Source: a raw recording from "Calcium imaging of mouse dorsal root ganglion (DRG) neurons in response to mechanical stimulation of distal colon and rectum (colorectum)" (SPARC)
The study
The authors record from T12 to S1 DRGs kept ex vivo and still connected to the colorectum, to characterise the mechanical and chemical sensitivity of colorectal afferents and map where their cell bodies lie.

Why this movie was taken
It is one recording of many, covering different mice, ganglia and stimuli, and was not chosen for what it shows. It films the L2 DRG of a male mouse (20.8 weeks, zymosan group). VGLUT2 sensory neurons express GCaMP6f (brighter when calcium rises); only a small share of a ganglion's neurons serve the colon. The stimulus, read from the file name, is fluid flow along the colorectal lining (mucosal shear); onset times are not recorded. Top: widefield fluorescence, reduced in size. Bottom: the same field, aligned, showing local rise over baseline relative to surroundings (black none, white 4%), lightly smoothed. It hides field-wide changes; focus shifts, movement or debris can light it up, and rings or crescents are probably dust. 175 frames, 0 to 34.8 s, one kept in 12, so brief events can be missed. Scale not recorded.

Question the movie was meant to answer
Do any neurons in this ganglion change fluorescence during the recording, and if so where and when?

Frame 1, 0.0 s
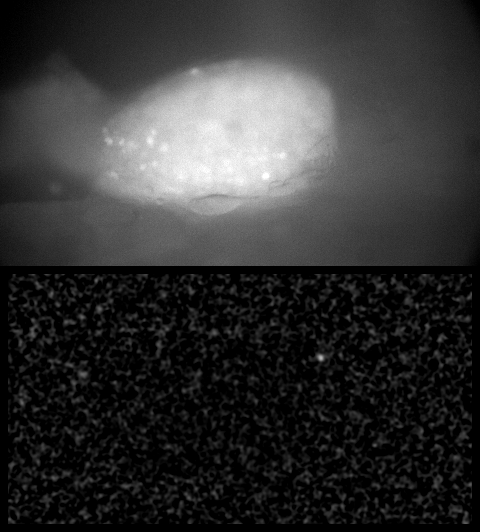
This is a whole L2 dorsal root ganglion, kept ex vivo with its nerve path to the colorectum intact. It houses the cell bodies of sensory neurons, each with one axon branch running out to a peripheral tissue and another toward the spinal cord. Colonic afferents of the lumbar splanchnic pathway are mapped in other work mainly to T10 to L1 [PMC12401814, PMC11263295], so L2 lies at or just beyond the edge of that range and few of these cells, if any, should serve the gut. Fluid shear along the mucosa would be expected to open mechanosensitive channels in some endings; spikes then reach the soma, where voltage-gated calcium channels admit calcium and GCaMP6f brightens within a fraction of a second, then dims over about 1 to 2 s as calcium is cleared [PMC6513768].

At this moment the ganglion looks largely quiet. Its body glows diffusely from many VGLUT2 neurons, much of it out-of-focus light, and the clusters of brighter somata near one end and along the lower margin show no matching rise over baseline, so their brightness probably reflects high reporter content or resting calcium. The exception is one compact, soma-sized rise just inside the ganglion's upper margin, at the end opposite those clustered cells. It may be a neuron already active, spontaneously or because of shear, but a single frame cannot separate this from movement or debris.

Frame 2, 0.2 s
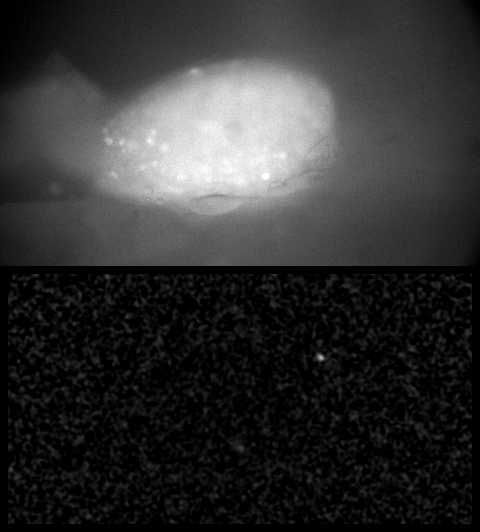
The ganglion stays quiet over this fifth of a second, apart from the same soma-sized spot just inside its upper margin, which holds its place and its strength, about 4% above its later resting level. Persistence makes random camera noise an unlikely cause. It also fits a neuron whose calcium is still raised, since GCaMP6f in a soma should dim little in 0.2 s, whether the cell fired just before the recording or is still firing. The spot is compact and the tissue hardly moves, and a slip of the glow's edge that small would change this point by only about 0.2%, so movement is a poor explanation. A later decay or a second rise would be better evidence of spiking.

The bright somata at the opposite end still show no matching rise. A very faint patch near the lower margin is too close to the background flicker to count as a response. With no stimulus time recorded, nothing here can yet be tied to mucosal shear.

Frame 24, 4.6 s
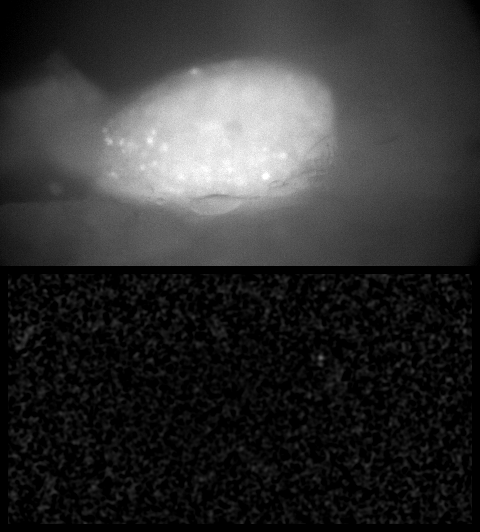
Three neurons, not one, probably carry calcium signals in this interval. The candidate just inside the upper margin first dips at 0.8 s, climbs again to its peak near 1.8 s, about 5% above rest, then declines to about half that by 4.6 s. A single spike's GCaMP6f transient in a DRG soma returns to baseline within 1 to 2 s [PMC6513768], so this cell probably fired again between 0.8 and 1.8 s, then slowed or stopped while pumps and mitochondria cleared a larger calcium load.

A second soma-sized spot, farther in from the margin at the same end, appears weakly at 0.4 s, jumps by about 1.8% at 1.0 s and fades by 1.6 s. A third, a cell among the clustered bright somata but not itself bright, rises by about 1.4% at 3.6 s and is gone by 4.2 s. A quick onset and sub-second decay suit one spike or a few in each. They are weak, but these two spots also give transients in other recordings of this ganglion, which makes noise less likely.

The tissue moves too little to imitate these signals. The bright somata themselves do not rise. Nothing marks the onset of shear, so the firing may be spontaneous.

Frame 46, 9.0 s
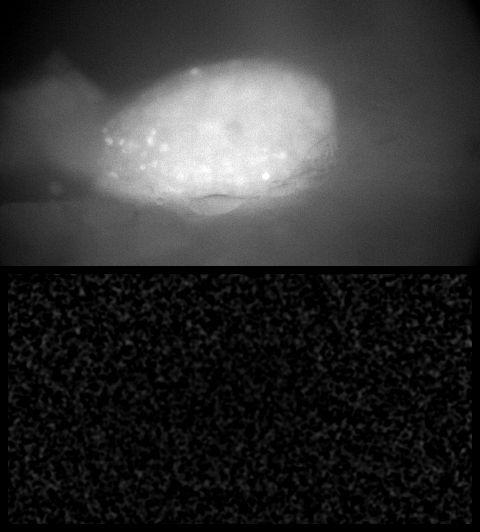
The candidate neuron at the upper margin is nearly back at rest as its calcium is cleared. Its signal picks up slightly at 5.4 s, is hard to see after about 7 s and is within about 1% of its resting level by 9.0 s; from its peak the decline follows a time constant of about 4 s. That is slower than a single spike's transient and suggests slow clearance, dwindling spikes or both.

The two other spots signal again, briefly. The cell among the clustered somata rises by about 1.4% at 5.2 s and fades within 0.4 s or so, and the cell farther in from the candidate rises by 1.0 to 1.3% at 7.2 to 7.4 s and is gone by 7.6 s. Repeats at the same soma-sized places support real, sparse spiking rather than flicker. A fainter patch above the clustered somata at 6.6 to 7.2 s could be another cell, with low confidence.

The clustered bright somata keep their resting glow without a rise. Isolated transients in single cells at unrelated times look more like spontaneous firing than a shared response to shear, but the missing onset time leaves that open.

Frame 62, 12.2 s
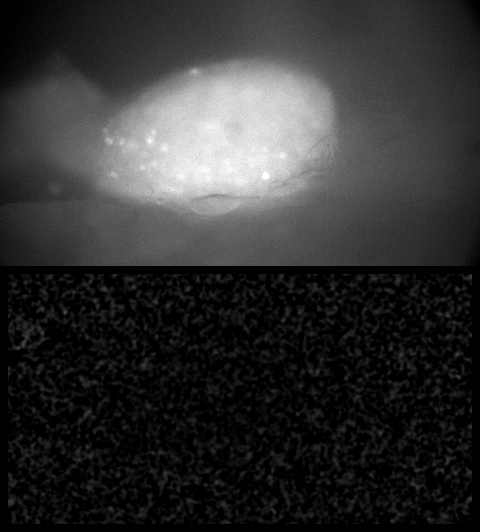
The ganglion stays quiet from 9.0 to 12.2 s: no soma shows a local calcium rise that stands above the background flicker. The candidate neuron inside the upper margin creeps down the last fraction of a percent toward rest and does not fire detectably again, and the two cells that gave brief transients earlier are silent. The clustered bright somata also hold their resting glow, as expected if their voltage-gated calcium channels are mostly closed and pumps are holding calcium steady.

A faint ring or crescent at 12.2 s lies well outside the ganglion, at the edge of the dim tissue beyond the clustered somata. The light there is so weak that a slight change at that edge can look like a rise, so it is not evidence of a neuron.

If shear has begun, it has not visibly recruited these neurons; sparse spikes, deep cells or brief events between sampled frames could still be missed.

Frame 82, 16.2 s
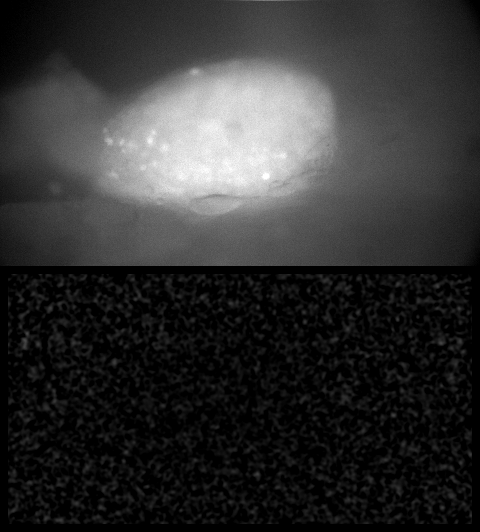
The ganglion remains at rest from 12.2 to 16.2 s: no soma, including the early candidate near the upper margin, the two cells that gave brief transients and the bright clustered cells, shows a local calcium rise above the background flicker. The candidate has shown no clear signal for about 9 s, so it is not firing in regular repeated bursts large enough to detect here. That fits one early bout of activity followed by slow calcium clearance.

The crescent outside the ganglion strengthens at 13.0 to 13.2 s, drops out by 13.6 s, returns at 13.8 to 14.0 s and shows weakly again near 16 s. It keeps returning to the same place at the edge of the dim tissue, which suits an unsteady edge better than a passing particle, and it raises no false signal over the somata.

Quiet somata are expected if shear has not started, or if few L2 neurons serve the sheared mucosa; this interval cannot separate the two.

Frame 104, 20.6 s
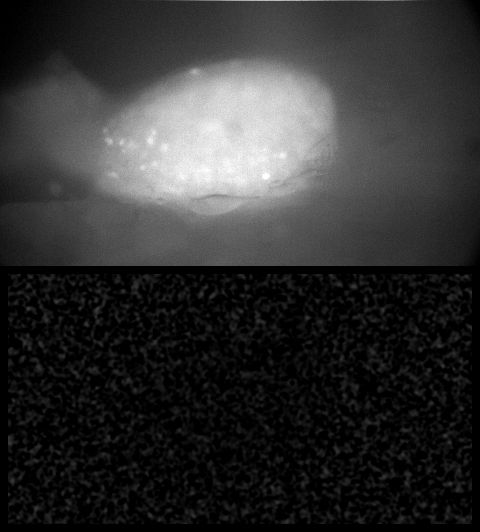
The ganglion's neurons remain mostly at rest from 16.2 to 20.6 s, with no soma showing a lasting local calcium rise. The early candidate near the upper margin shows at most a one-frame flicker at 18.2 s, too brief for GCaMP6f to report a spike, so its activity has not convincingly recurred. A faint soma-sized patch above the clustered bright somata rises by about 1.3% at 18.4 to 18.6 s and fades by about 19.2 s. That time course would suit a spike or two in one cell, but it happens once and is barely above the background flicker, so it is only a possible transient.

The clustered somata keep their steady glow, consistent with stable resting calcium. Sustained firing in a surface neuron would probably have appeared in several successive frames, since GCaMP6f decays slowly relative to the sampling interval. Its absence argues against strong, sustained recruitment of visible cells here, but not against single spikes, deep neurons or shear that has yet to begin.

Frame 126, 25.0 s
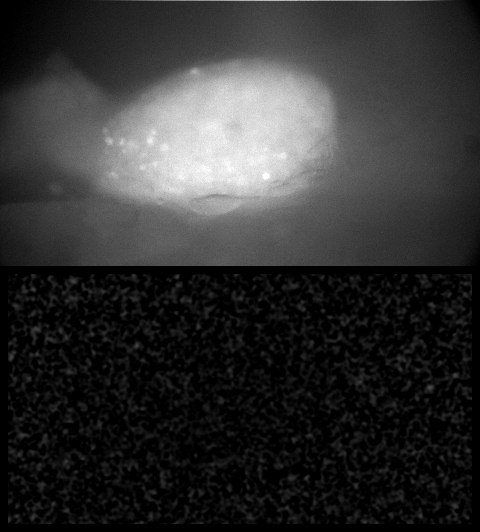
The ganglion's neurons stay at rest from 20.6 to 25.0 s, with no soma showing a local calcium rise clearly above the background flicker. The early candidate near the upper margin has shown no clear signal for about 18 s, and the two cells that gave brief transients earlier are silent. The clustered bright somata, and the single bright cell on the upper margin, keep their glow without a rise, so that brightness still reads as reporter content or steady resting calcium rather than firing.

A very faint patch above the clustered somata near 22 s lies where one was seen at 6.6 to 7.2 s, which would fit a weakly active cell, but it is too close to the flicker to count. A faint speck at 25.0 s lies in the medium beyond the ganglion, where there are no cell bodies, so it is noise or debris.

If shear was under way during these seconds, it drove no strong, sustained firing in the visible cells. That would fit L2 having few shear-sensitive colonic neurons, but an undocumented onset leaves a later stimulus equally possible.

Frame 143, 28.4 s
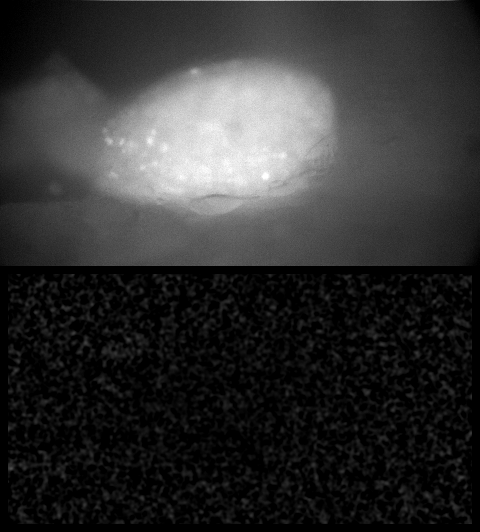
The ganglion's neurons stay at rest from 25.0 to 28.4 s, with no soma showing a local calcium rise above the background flicker. The early candidate near the upper margin has shown no clear signal for nearly 22 s, and the clustered bright somata keep their glow unchanged.

Two faint patches appear, neither over visible cell bodies. One, at 25.4 to 25.6 s, is the unsteady edge of the dim tissue beyond the clustered somata, where crescents appeared before, and is gone by 26.2 s. The other, at 28.4 s, is broader than a soma and sits at the steep edge above that cluster. The whole ganglion slips very slightly sideways between about 26 and 28 s, which could light up such an edge, so movement or flicker explains it better than a neuron's transient, unless it persists.

Any shear applied in these seconds therefore drove no strong, sustained firing in the visible neurons; sparse spikes or deep cells could still escape detection.

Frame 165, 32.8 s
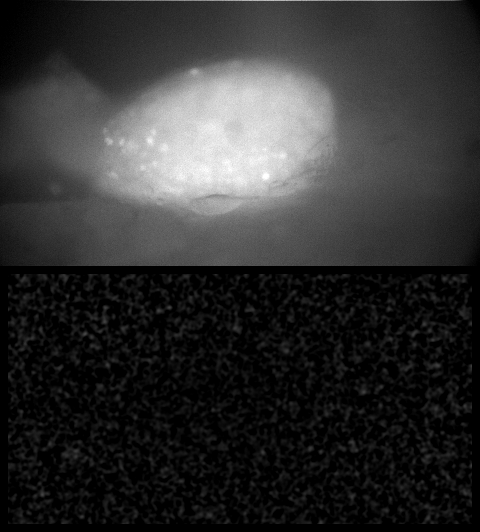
The ganglion's neurons remain at rest from 28.4 to 32.8 s, with no soma showing a local calcium rise above the background flicker. The broad patch above the clustered somata is gone by 29.2 s. It did not persist, so flicker or slight movement remains the better reading than a neuron's transient. A faint patch at 32.8 s lies in the dim area beyond that cluster, outside the ganglion and near a blurred round object, so debris or movement is likelier than a cell.

The early candidate near the upper margin has shown no clear signal for about 26 s, and the two cells that gave brief transients have not convincingly done so again since about 7.4 s. With some 2 s left, the ganglion's detectable activity is therefore concentrated at the start. Without an onset time this could be an early response to shear or spontaneous firing that happened to fall there. The clustered somata keep their glow without a rise, which fits few or no shear-driven neurons among the visible cells, though weak or deep responses could be missed.

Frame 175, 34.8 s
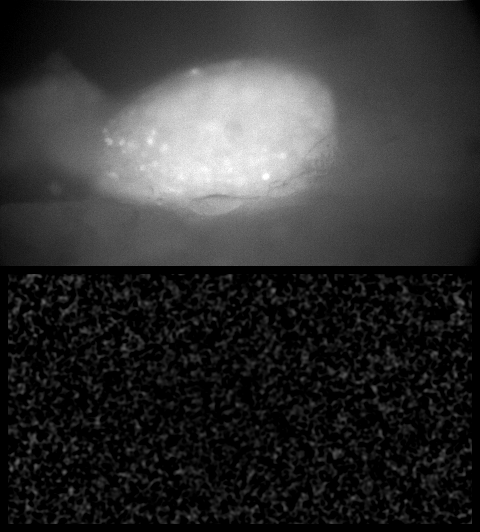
The ganglion's neurons end the recording at rest: from 32.8 to 34.8 s no soma, including the clustered bright cells, shows a local calcium rise. Flicker strengthens at 34.8 s, but it does so in the empty medium as much as over the ganglion, and as it did in the first frame, so it is noise rather than many neurons firing together. The faint patch seen beyond the cluster at 32.8 s does not persist.

Over the whole 34.8 s, the strongest signal is the soma-sized spot inside the upper margin, raised from the first frame, peaking again near 1.8 s and fading with a time constant of about 4 s. It is probably one neuron clearing calcium after a bout of firing, since the ganglion moves far too little to produce it. Two other somata probably gave isolated transients of 1 to 2%, one at 1.0 and 7.2 s, the other at 3.6 and 5.2 s. The visible cells give no clear shear response: the brief transients are unsynchronised, and both cells also signal during distension recordings of this ganglion. Few shear-sensitive afferents are expected here, since mucosal afferents are rare in the colon and muscular-mucosal ones are absent from the splanchnic supply [PMC6288476]. Weak, brief or deep responses, or a stimulus that never overlapped these frames, cannot be excluded.

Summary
The L2 ganglion houses sensory neurons whose axons link peripheral tissues with the spinal cord. Few should serve the colorectum, since splanchnic colonic afferents are mapped mainly to T10 to L1 [PMC12401814, PMC11263295]. Shear that excites a mucosal ending should send spikes to the soma, where voltage-gated channels admit calcium and GCaMP6f brightens, then dims as calcium is cleared. Here the ganglion was mostly quiet. One soma-sized spot inside the upper margin, at the end opposite the clustered bright somata, was about 4% above rest at 0.0 s, dipped at 0.8 s, rose again to about 5% near 1.8 s, then faded with a time constant of about 4 s and was hard to see after about 7 s. It was probably a neuron firing repeatedly and then clearing calcium. Two other somata probably gave brief, weak transients of 1 to 2%: one farther in from the margin at the same end, at 1.0 and 7.2 to 7.4 s, and one among the clustered bright cells but not itself bright, at 3.6 to 4.0 and 5.2 s. The bright somata kept their glow without a rise, so their brightness probably reflects reporter content or steady resting calcium. Later patches were too weak to count or lay outside the ganglion.

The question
Yes: one neuron very probably changed, and two more probably did. The candidate at the upper margin is clear from 0.0 to about 6 s, with a second climb between 0.8 and 1.8 s. Movement is a poor explanation, because the tissue's drift would change that spot by only about 0.2%, and in a distension recording of the same ganglion this place rises by about 6% in steps. The two brief sites are near the limit of detection, but each repeats here and each signals in other recordings of this ganglion, under distension as well as shear. A faint patch above the clustered somata at 6.6 to 7.2 s, and another close by at 18.4 s, are only possible transients. After 7.4 s no other soma gave a convincing rise. Without a shear onset time none of this can be tied to the stimulus, and the brief transients look more like sparse spontaneous firing. Transients below about 2%, deep cells, events between sampled frames and field-wide responses could be missed.

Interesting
1. The candidate's signal fell with a time constant of about 4 s, whereas a single spike's transient in these somata is gone within 1 to 2 s [PMC6513768]. With the second climb near 1.8 s, this suggests repeated firing that dwindled, slow calcium clearance, or both. Medium confidence. Test: analyse every recorded frame, start the recording earlier to catch the onset, and block conduction in the nerve to see whether the firing comes from the periphery.

2. The cell farther in from the candidate gave isolated transients in all four recordings examined from this ganglion, two with shear and two probably with distension. It may be spontaneously active rather than driven by the colon, perhaps because of zymosan treatment or the dissection. Low to medium confidence. Test: record with no stimulus, and compare saline mice.

3. A few somata, clustered at one end and along the lower margin, stay much brighter than their neighbours. They may express more GCaMP6f, lie closer to focus, or have raised resting calcium from damage. Their steadiness is clear; the cause is uncertain. Test: step through focus, depolarise with high potassium to see whether they still respond, and stain for reporter level and injury markers such as ATF3.

4. A round dim patch persists in the middle of the ganglion. It could be cells lacking VGLUT2-driven reporter, a vessel, or something lying over the tissue. Low confidence. Test: confocal imaging with neuronal and vascular stains.

